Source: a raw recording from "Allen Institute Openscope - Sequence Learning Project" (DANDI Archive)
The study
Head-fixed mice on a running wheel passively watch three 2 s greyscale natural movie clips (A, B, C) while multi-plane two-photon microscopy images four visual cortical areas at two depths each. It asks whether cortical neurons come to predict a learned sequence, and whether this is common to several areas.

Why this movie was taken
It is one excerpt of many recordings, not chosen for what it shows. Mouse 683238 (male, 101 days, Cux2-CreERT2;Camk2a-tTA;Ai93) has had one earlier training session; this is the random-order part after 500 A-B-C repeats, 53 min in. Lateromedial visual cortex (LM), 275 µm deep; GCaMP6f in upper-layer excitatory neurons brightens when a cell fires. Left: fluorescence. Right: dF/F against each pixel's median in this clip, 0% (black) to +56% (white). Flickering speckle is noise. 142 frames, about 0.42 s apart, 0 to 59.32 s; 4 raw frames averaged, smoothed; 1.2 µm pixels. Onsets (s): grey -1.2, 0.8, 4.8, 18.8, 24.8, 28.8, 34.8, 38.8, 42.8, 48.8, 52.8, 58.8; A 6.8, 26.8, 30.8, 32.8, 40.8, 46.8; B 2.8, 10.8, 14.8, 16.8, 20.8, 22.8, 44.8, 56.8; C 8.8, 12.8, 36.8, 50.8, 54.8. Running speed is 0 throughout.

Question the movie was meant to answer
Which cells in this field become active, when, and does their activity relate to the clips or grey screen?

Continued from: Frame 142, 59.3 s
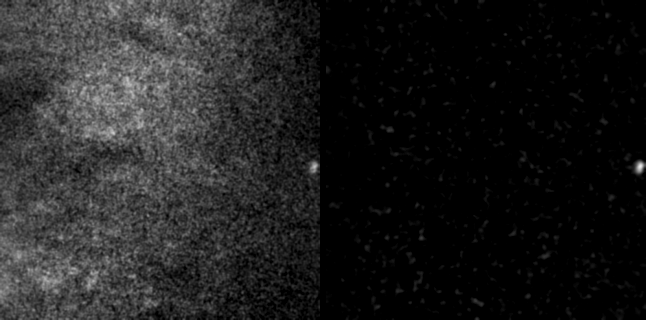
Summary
LM's upper-layer pyramidal neurons combine visual input with local recurrent excitation, and spiking admits calcium that GCaMP6f reports. Here they fire sparsely: about three of some 120 active spots at a typical moment and 16 at most, with near silence at 6.3, 22.7, 30.3 and 52.2 s. Grey screens contain loose or clustered bursts (2.1, 20.2, 25.7, 40.0 s), so firing does not require a moving image; with the mouse still, internal drive is likely. Clips also recruit cells in staggered order. A lower-left-corner cell fires in five of six A presentations: at 8.0 to 8.8 s, from 28.2 to 29.4 s (into grey), at 31.6 s, from 33.7 to 34.9 s and from 41.7 to 42.9 s. The broadest burst, at 34.1 s in A, narrows by 34.5 s. A lower-central cell is strongly active from 45.4 s in B to 48.0 s in A, outlasting its clip. By 59.3 s only a right-edge cell remains active. Isolated bursts lose about half their signal per frame, consistent with calcium clearance; longer signals probably reflect repeated spiking.

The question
The movie answers this partly. It shows clearly which cells become active and roughly when, but only one has a convincing clip relationship. The lower-left-corner cell responds in five of six A presentations, never starts in B, C or grey, and reaches its peak 0.8 to 1.4 s into A; shuffling the clip labels does not reproduce this, even allowing for the number of cells. Four responses followed grey and one followed A, which favours content over sequence position; the one failure, at 46.8 s, was the only A after B. Weaker candidates do not survive that correction: a cell at the left of the bright tissue and a left-edge cell, each in three A presentations only; a lower cell active late in six of eight B presentations but also in C and grey; and a far upper-left cell that fires mainly in grey (20.2, 43.8, 50.1, 54.7 s). The best early C candidate, at the bottom, never repeated. Late-grey firing is variable (20.2, 40.0 and 54.7 s, versus silence at 6.3 and 30.3 s), so anticipation is not shown. Five to eight presentations per clip are too few for more.

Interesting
First, the corner cell's A response varies in strength and timing: moderate at 8.0 s, early and short in the A at 30.8 s, saturating in the immediate repeat at 32.8 s, lasting 0.6 s into grey after the A at 26.8 s, and absent at 46.8 s. The strong immediate repeat argues against simple repetition suppression. In a recording of the same mouse from the previous day, the same cell fires clearly in three of ten complete A presentations and two of five B presentations, never in C, so it prefers A rather than being exclusive to it. In primary visual cortex, movie responses keep their timing while their gain drifts across weeks (PMC8397750). Brain state or recurrent gain could explain the variation; its cause is a guess. Pupil size, facial movement and population activity could be tested as predictors over many A trials.

Second, neighbouring cells sometimes fire together in grey, about 16 µm apart at 2.1 s and 26 µm apart at 40.0 s, the latter with a process probably belonging to one of them and one cell leading by a frame. Similarly tuned cells are preferentially connected in mouse visual cortex (PMC11981947), so local subnetworks or shared input could explain this; confidence is low to moderate. Neuropil-corrected correlations against distance, tested with shuffles, then holographic stimulation of one cell, would distinguish these.

Third, some firing crosses stimulus boundaries: the central upper cell from grey into A (39.5–42.1 s), the lower-central cell from B into A. Persistent recurrent activity could carry stimulus history. Sustained signal is clear; a memory role is speculative. Deconvolved traces should be compared across every preceding-clip pairing.

